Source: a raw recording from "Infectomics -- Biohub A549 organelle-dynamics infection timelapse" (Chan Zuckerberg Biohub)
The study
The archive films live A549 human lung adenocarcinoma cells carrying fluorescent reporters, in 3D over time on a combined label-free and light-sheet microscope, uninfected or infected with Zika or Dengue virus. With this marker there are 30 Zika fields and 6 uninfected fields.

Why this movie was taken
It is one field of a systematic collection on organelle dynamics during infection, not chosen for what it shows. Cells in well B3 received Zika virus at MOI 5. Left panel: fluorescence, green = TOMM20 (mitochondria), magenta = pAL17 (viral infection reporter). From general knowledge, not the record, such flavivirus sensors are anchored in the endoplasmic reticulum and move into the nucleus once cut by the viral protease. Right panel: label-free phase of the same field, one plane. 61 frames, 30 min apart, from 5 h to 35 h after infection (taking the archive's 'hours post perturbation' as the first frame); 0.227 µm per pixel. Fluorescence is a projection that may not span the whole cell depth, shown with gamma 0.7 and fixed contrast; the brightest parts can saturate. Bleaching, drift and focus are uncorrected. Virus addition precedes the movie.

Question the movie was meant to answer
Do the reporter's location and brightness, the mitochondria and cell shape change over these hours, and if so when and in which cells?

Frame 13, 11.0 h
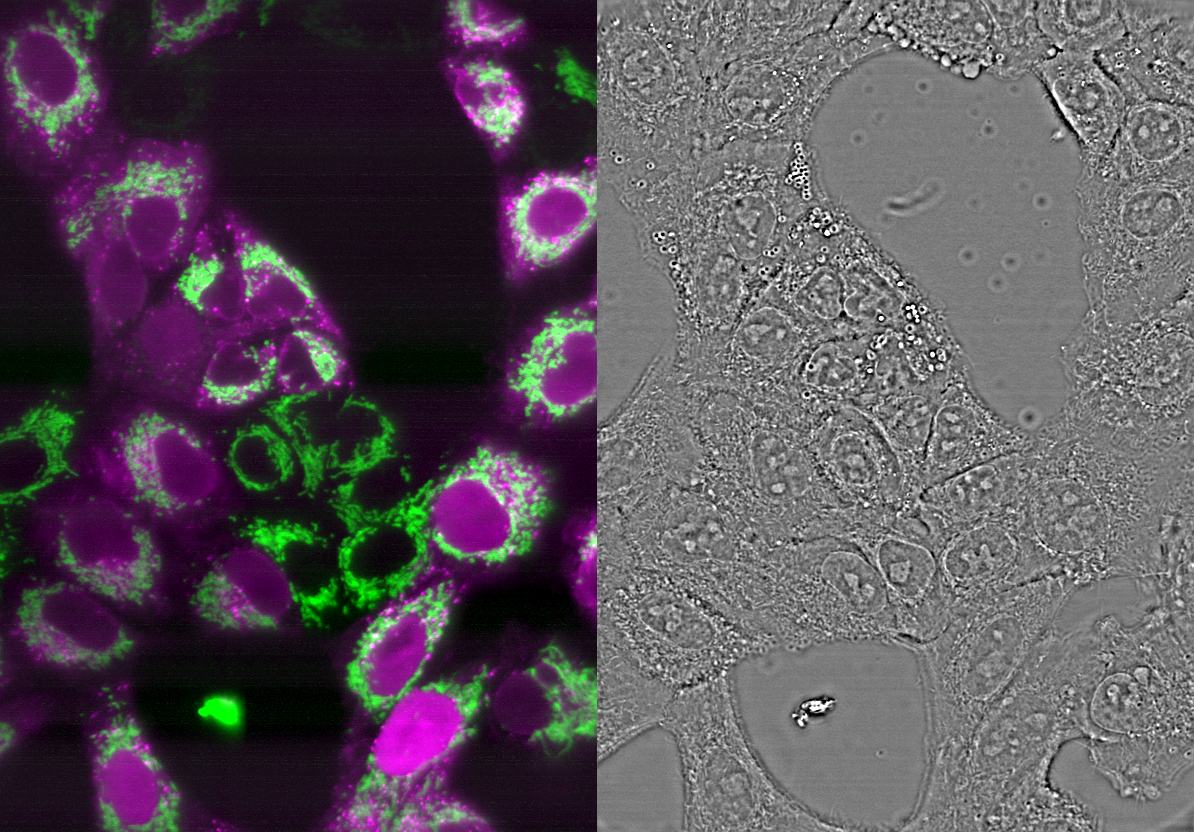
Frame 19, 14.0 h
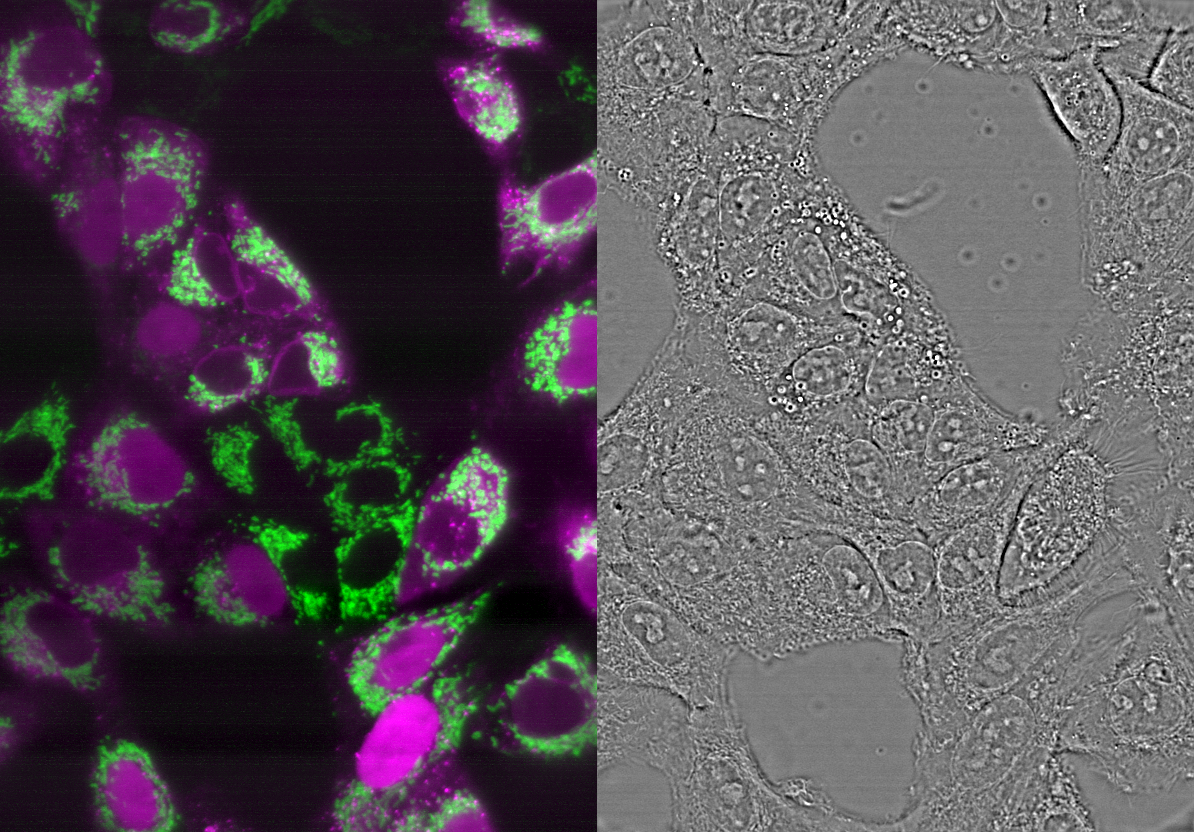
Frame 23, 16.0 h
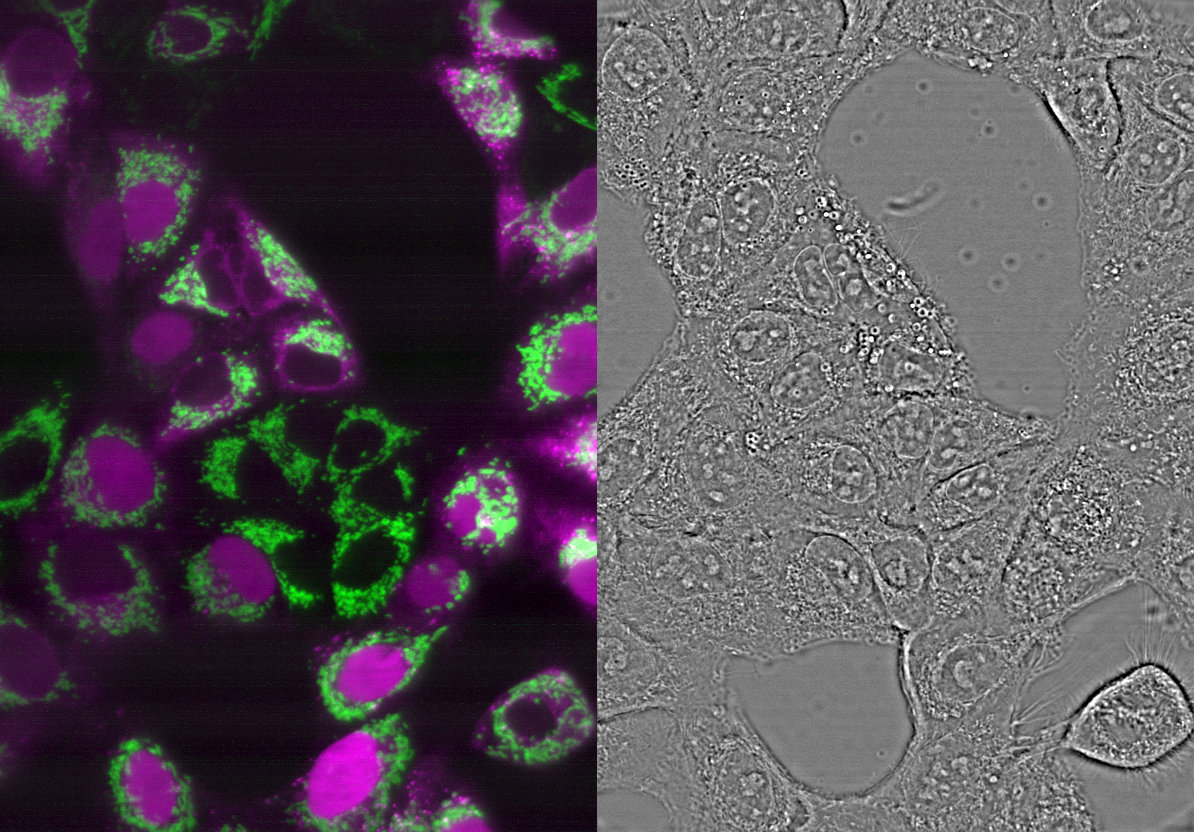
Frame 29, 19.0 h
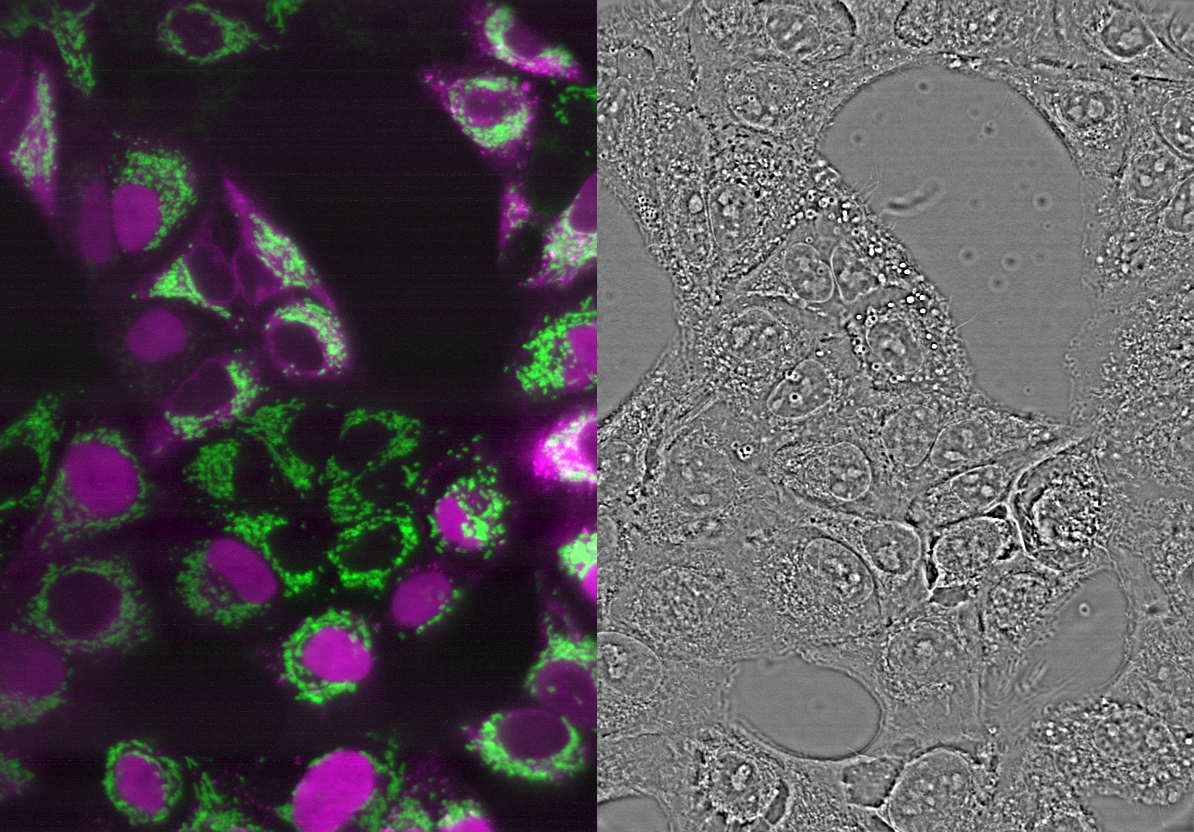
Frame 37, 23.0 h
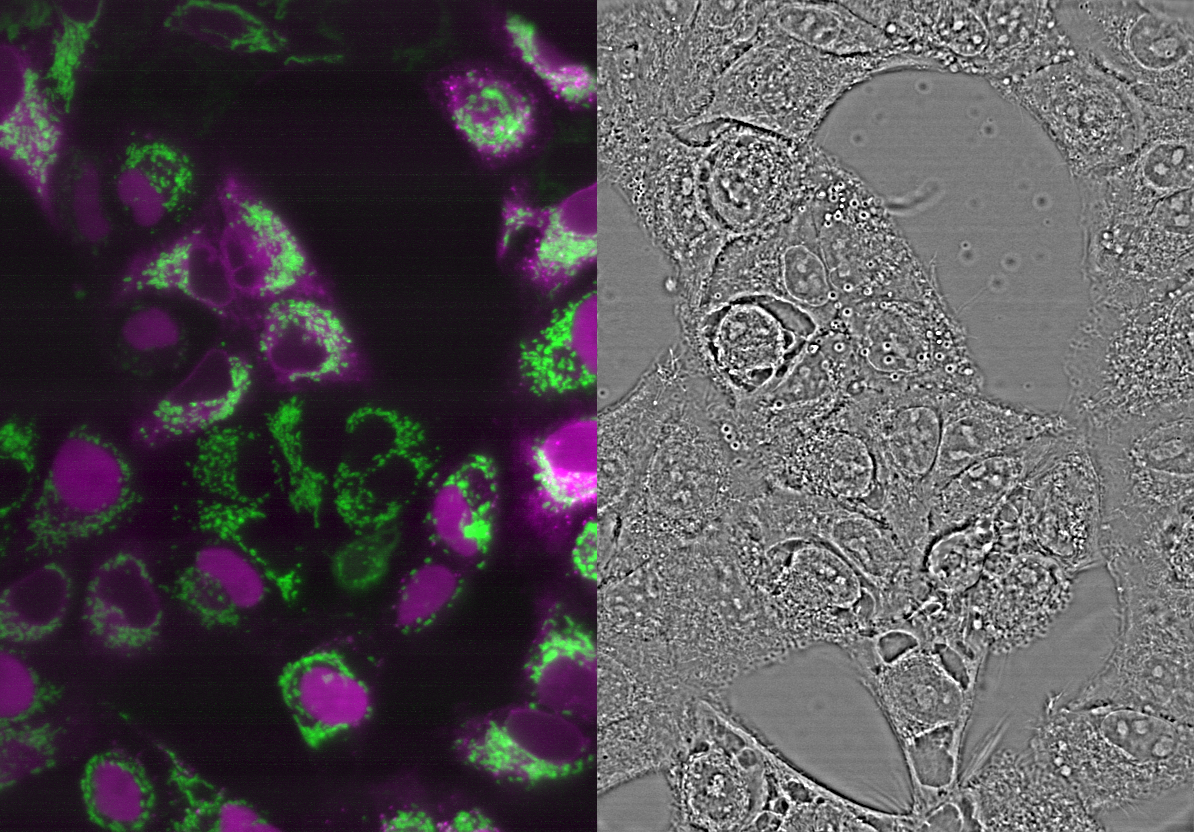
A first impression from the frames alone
Nuclear pAL17 sorts cells by later fate: reporter-rich nuclei precede death, reporter-poor nuclei stay attached. Seen: by the notes' tally, seven of ten followed cells with nuclei brighter than cytoplasm at 20 h died by 35 h. Of ten with dimmer nuclei one died, and only after its nucleus brightened. Known: flavivirus sensors of this type enter the nucleus after NS2B-3 cleavage. Inference: productive infection, not culture stress, selects the cells that die. At MOI 5 a persistent reporter-poor fraction is itself unexpected and may be uninfected, restricting or late.

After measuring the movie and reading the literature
Zika sensor's move into nucleus precedes most deaths
In four filmed fields from four Zika-infected wells, 31 of 51 cells whose infection sensor was brighter in the nucleus at 20 hours had died by 35 hours, against 4 of 59 cells whose sensor was not, but one well alone was not significant and three cells died without a lasting shift.

What could not be tested comes first. No stain shows which cells are infected, I opened 4 of 30 Zika fields and 2 of 6 control fields, control cells were not tracked one by one, and I used a 20 h landmark rather than a full survival analysis.

Within those limits, the first reader's pattern holds. In B3 I found the same seven deaths among ten bright-nucleus cells. The one dim cell said to have died already measured N/C 1.58 at 20 h, so the corrected count is 8/11 against 0/10. In the best-timed cells, A-D, the sensor became brighter in the nucleus at about 11-14 h and death followed 10-19 h later. Nuclear signal itself rose in B, C and D; in A only the ratio rose.

Three more wells point the same way: A3 10/14 v 1/14, B4 8/17 v 0/18, A4 5/9 v 3/17. A4 alone is not significant and weakens further at a stricter cutoff. Pooled, 31/51 shifted cells died against 4/59 unshifted. Fates were scored unblinded, sisters are included, and worst-case handling of lost cells would cut the risk ratio from about 9 to about 3. Two uninfected fields showed no filled nuclei and no dead clusters, although my automatic texture index failed as a control because it rose with crowding.

The simplest account is that infected cells cut the sensor and later tend to die. The association and order are seen; cleavage and cause are inferred. The projection may blur borderline nuclei and debris may hide cells, but this would not readily fill nuclei only in infected wells.

Two parts of the claim go too far. The shift does not fix fate: 20/51 shifted cells were attached at 35 h, nuclear brightness did not predict which died, and three A4 cells died with no lasting shift. And the dim fraction is not clearly unexpected at MOI 5: the titre may not apply to A549, and some dim cells convert late in all four wells. Interferon restriction (PMC7290589, abstract only) is possible but untested.

The nearest paper I opened, FlavER (PMC9640912), reports the same kind of shift from about 8 h in dengue infection; the passages I read do not relate it to death. PMC7349056 treats Zika apoptosis as known. What remains new is a per-cell count in Zika-infected A549 cells. My search was short. Longer films, blind scoring of all 36 fields and NS3 or dsRNA staining would settle what is open.

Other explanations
1. Nuclear signal is a consequence of dying: about 0.07. Against: a 10-19 h lead in A-D with nuclei intact in phase. It may explain D15's single-frame rise.
2. Culture stress, light or crowding as main cause: about 0.05. For: three unshifted deaths in A4; one cell at the edge of a control field looks blebbed at frame 36. Against: no dead clusters in two control fields. My automatic phase-texture index went against a simple contrast, rising in control other8 from 10.8 to 35.6, similar to infected fields; I attribute that to crowding but it gives no support.
3. Expression, bleaching or projection: about 0.05. Signal falls everywhere; in A only the ratio rose. Against: dim cells with clear ER networks and nuclear rims, and rising absolute nuclear signal in B-D.
4. Projection and loss of view: the fluorescence projection can add overlying ER to the nuclear reading, phase is one plane, and debris of one cell can lie over another. These can misclassify borderline cells or misassign a death, but do not readily make filled nuclei only in infected wells.
5. For the persistent dim cells: late infection (seen in some), no infection, or interferon restriction (about 0.2 as contributor); untested.
6. Unshifted A4 deaths: bystander, uncut sensor or background death; not separable.

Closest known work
Nearest opened: PMC9640912 (keyword passages), FlavER, an ER-anchored sensor with a nuclear localisation signal cut by dengue, Zika and yellow fever proteases; in live dengue infection it enters nuclei from about 8 h and increases. Same: sensor logic and early onset. Differs: dengue, imaged for 20 h; no passage returned for 'death', 'apopto' or 'survive' links shift to death. It cites earlier reporters (Jones 2010, Medin 2015, McFadden 2018, Pahmeier 2021) that I did not open.
PMC7349056 (passages): says Zika causes apoptosis and RIG-I signalling protects A549 cells; wild-type A549 lost no confluency over 6 days at MOI 0.1, which differs from the deaths here at MOI 5.
PMC7290589 (abstract): type I interferon restricts Zika in A549. PMC12336820 (abstract): protease reporter study. PMC5519205 (abstract): cell survival of cytopathic infection.
Left as new: only the per-cell count of shift against later death for Zika in A549, in four fields.

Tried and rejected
Phase-texture debris index as a death count: rejected, rises with crowding in controls. Nuclear brightness within shifted cells: no effect. Backward tracks through mitosis or rounding (P, Q, R, X, F): not used for onset. Cells lost at edges, to neighbours or by division were censored. By hand arithmetic from a check, if all six censored shifted cells survived and all seven censored unshifted cells died, the count would be 31/57 v 11/66, a risk ratio of about 3, so censoring could shrink but not reverse the pooled result. A4 crops: D2, D8, D15 are real deaths, D12 a mitotic rounding; D19 (N/C 1.04, borderline) counts as shifted; B7 re-scored as dead after frame 55. Other cutoffs before B7 was re-scored: 0.9 gave 30/54 v 4/56, 1.2 gave 29/49 v 5/61. MOI 5 predicts 0.7% uninfected only if the stock titre applies to A549, which the record does not state.

